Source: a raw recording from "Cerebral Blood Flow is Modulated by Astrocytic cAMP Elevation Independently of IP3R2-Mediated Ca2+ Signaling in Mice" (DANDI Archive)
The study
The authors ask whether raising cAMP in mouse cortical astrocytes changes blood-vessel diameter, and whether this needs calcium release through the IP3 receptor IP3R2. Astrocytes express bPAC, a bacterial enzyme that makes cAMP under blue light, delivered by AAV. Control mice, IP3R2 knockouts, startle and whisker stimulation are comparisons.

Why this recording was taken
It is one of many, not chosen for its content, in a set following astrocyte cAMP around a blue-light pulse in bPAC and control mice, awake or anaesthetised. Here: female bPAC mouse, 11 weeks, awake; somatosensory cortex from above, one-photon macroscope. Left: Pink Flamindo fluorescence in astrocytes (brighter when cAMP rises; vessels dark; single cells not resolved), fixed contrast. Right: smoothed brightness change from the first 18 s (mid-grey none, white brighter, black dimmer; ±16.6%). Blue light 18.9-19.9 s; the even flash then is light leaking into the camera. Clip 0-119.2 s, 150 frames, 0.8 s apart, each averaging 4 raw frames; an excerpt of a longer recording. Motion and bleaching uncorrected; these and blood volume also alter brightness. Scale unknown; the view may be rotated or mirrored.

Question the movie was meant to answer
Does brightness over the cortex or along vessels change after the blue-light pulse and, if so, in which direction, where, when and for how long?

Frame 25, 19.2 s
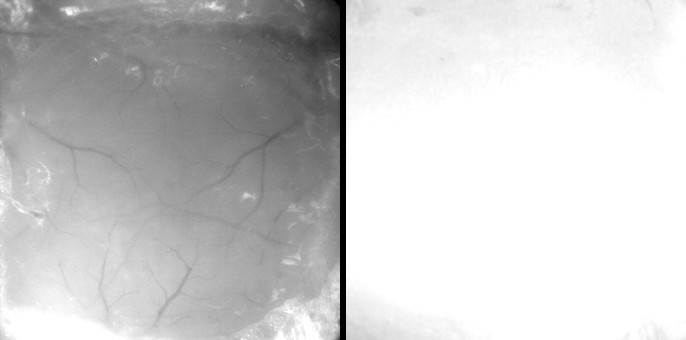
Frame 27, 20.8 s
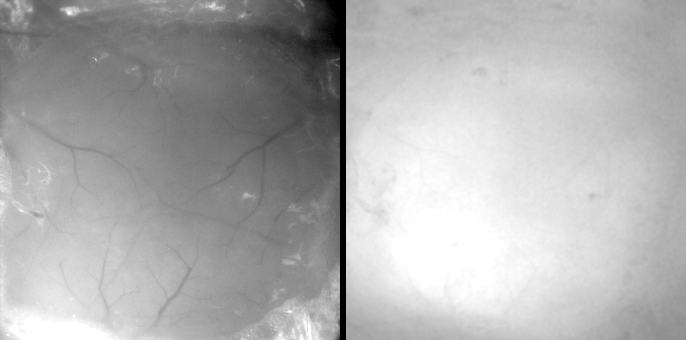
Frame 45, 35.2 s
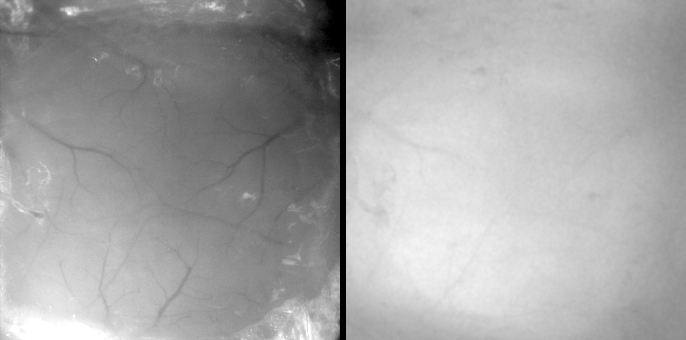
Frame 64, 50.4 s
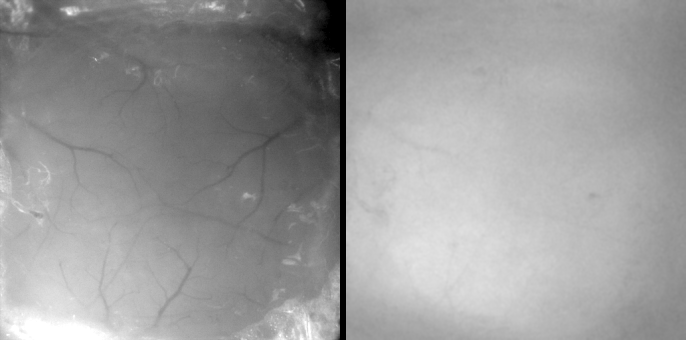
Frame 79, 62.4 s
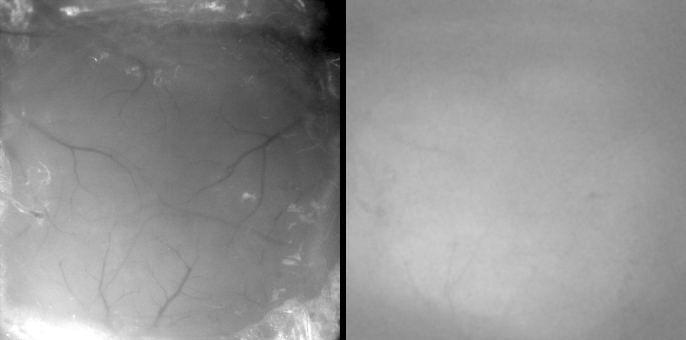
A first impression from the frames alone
The straight vessel's dark trace comes and goes independently of the cAMP signal. Seen: the trace is absent or very faint at 20.8-27.2 s, when tissue is brightest. It is clear at 30.4, 35.2 and 36.8 s, almost gone at 40.8 s, back at 47.2 s, hardly visible at 60.8 s, clear again at 64.0 s, and faint at 110.4 s when tissue is below baseline. This corrects the notes' wording that it stays dark throughout. Established: a fixed, sensor-free vessel inside brightened tissue should have a dark trace that scales with tissue signal. Inference: that explanation alone fails here, so the vessel's blood content, calibre or depth must change. Delayed filling of a vein after arteriolar dilation is one possibility; vessel type is not known. The map's ceiling could hide part of the trace in the patch at 20.8-27.2 s but cannot explain the later comings and goings.

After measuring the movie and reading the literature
Awake vessel fluctuations ride on the cAMP response
In one awake mouse filmed twice, a vessel's dark trace strengthened and weakened after the light pulse, but it already fluctuated before the pulse together with most other vessels measured, so most of the coming and going is probably ordinary ongoing blood-volume change, although the first deepening about 7-10 s after the light may have been set off by it.

First, what is not shown. Vessel diameter, oxygenation, vessel type and animal movement were not measured, so the cause is inferred. The vessel itself can be followed in three movies of one mouse; there is one control and one anaesthetised movie.

After blue light drives cAMP up in astrocytes, the cortex brightens by about 13% and vessels, which carry no sensor, stand out darker. The first reader saw one straight, faint vessel whose trace came and went. The pixels bear out the sequence: contrast gains of 0.33 points at 20.8 s, 0.65 at 30.4 s, 0.29 at 40.8 s, 0.47 at 47.2 s, 0.28 at 60.8 s and 0.47 at 64.0 s, over a baseline of 1.37 with SD 0.12. But the trace never vanishes: 55 of 55 frames lie above the baseline mean, and its faintness at 20.8-27.2 s is exaggerated by clipping in the map.

Depth does not follow tissue brightness over these frames (r = -0.16), so a fixed vessel in brighter tissue cannot be the whole story. Yet most of the fluctuation is probably not a response to cAMP. It was there before the light (SD 0.118; 0.101-0.133 after), and so was its coupling to a slim neighbour (r 0.84) and to A2 (0.59). The repeat run agrees on coupling (0.92 and 0.65). In 5 of 5 awake movies, including the control, vessels deepened when tissue dimmed before any light (r -0.45 to -0.84), as extra blood would do. Under anaesthesia (1 movie, shorter pulse) the fluctuation is about 2-4 times smaller and depth follows the tissue signal (R2 0.92).

Three results go against a purely ongoing cause. In the repeat run fluctuation more than doubled after light (0.147 to 0.351) before settling. The vessel's largest deepening came 7-10 s after light in both awake runs. One long vessel does not share the fluctuation. The first deepening may therefore be light-evoked. A consistent vein lag is not supported: it is absent in the repeat and reversed under anaesthesia. A small focus contribution is possible, and aliased heartbeat or breathing cannot be tested at 0.8 s per frame.

Spontaneous vasomotion in awake mice, and vessels as shadows in astrocyte-expressed fluorescence, are published (PMC11023696); spontaneous diameter changes were measured in a similar set-up (PMC10487464). The source paper could not be found. What is left is a caution: single awake trials of vessel contrast need the pre-pulse fluctuation as their noise level.

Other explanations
1. Light-evoked deepening at about 26-30 s, including delayed filling of a vein (about 25% for that first peak; under 5% for the later ones). For: peak times above; between-run r 0.33 over 21.6-59.2 s; sharp A1 and A2 peak at 21.6-22.4 s before the straight vessel at 28.8 s in this run. Against a vein lag: in the repeat A2 and the straight vessel both peak at 26.4 s; under anaesthesia the straight vessel peaks first (24.0 against 31.2 s); best lag to A2 is 0 s in both awake runs. The test needed, many repeated pulses, is not possible with 2 awake runs of this mouse here. A light-startle effect would also fit; the one control does not show a rise.
2. Focus or z-movement (about 10% as a contribution). For: width falls as depth rises; debris patches correlate weakly (r 0.16-0.36 after removing tissue brightness; with A2 and UR up to 0.46). Against: A2 width stays 3.97-4.09 px, the long vessel follows a different course, tissue dims at the same time. No z-record exists.
3. Static vessel in changing tissue alone (under 3% for the fluctuation). Against: r -0.16 in this run and -0.08 in the repeat. It fits the slow part under anaesthesia (R2 0.92).
4. Display clipping (under 2%): see observation.
5. Heartbeat or breathing aliased by slow sampling (about 5%): not testable at 0.8 s per frame; correlation between successive frames of 0.49 says the signal is mostly slower than that.

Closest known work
Nearest, opened: PMC11023696, Plastic vasomotion entrainment. Same - awake head-fixed mice, macroscope, spontaneous irregular vasomotion that behaviour may interrupt; and vessels as dark shadows in astrocyte-expressed fluorescence. Differs - visual stimulation, other fluorophores, no cAMP manipulation. What is left as new: only that such fluctuation is visible in these Pink Flamindo movies around a bPAC pulse, which is a new setting and not a new phenomenon.
PMC10487464 (opened): awake thinned-skull macroscope, blue light on an astrocyte opsin, spontaneous diameter changes used to recognise arterioles, and a small hyperaemia after light in controls too. Differs - Gq/calcium, labelled plasma.
PMC11931294 (opened): venous and arterial haemoglobin changes at spontaneous locomotion. Differs - no astrocyte manipulation.
PMC6981284 (opened with vessel and blood search words, no match): astrocyte cAMP in behaving mice.
PMC5544736 (abstract only): Pink Flamindo, 567/590 nm.

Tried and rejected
Projection, averaging, excerpting: one-photon images sum over depth, so overlap and out-of-focus light shrink the trace but do not create pre-pulse coupling between separate vessels. Averaging 4 raw frames could alias heartbeat or breathing (not testable). Only 18 s precede the pulse, so the baseline SD rests on 22 frames. 8-bit gamma coding was inverted; the sham line sets the noise.
Registration changed nothing. SVD mixed vessel groups with drift; guide only. Debris contrast is dominated by tissue brightness; partial correlations used. The automatic faint-vessel mask was poor (negative depth in the main movie) and is not used. Anaesthetised alignment is fair (r 0.76); the mask result does not need it. My first lag figure (r -0.70 at +0.8 s, frames 29-90) falls to -0.48 over all later frames, -0.52 in the repeat. Under anaesthesia the sign after light is reversed (+0.73).

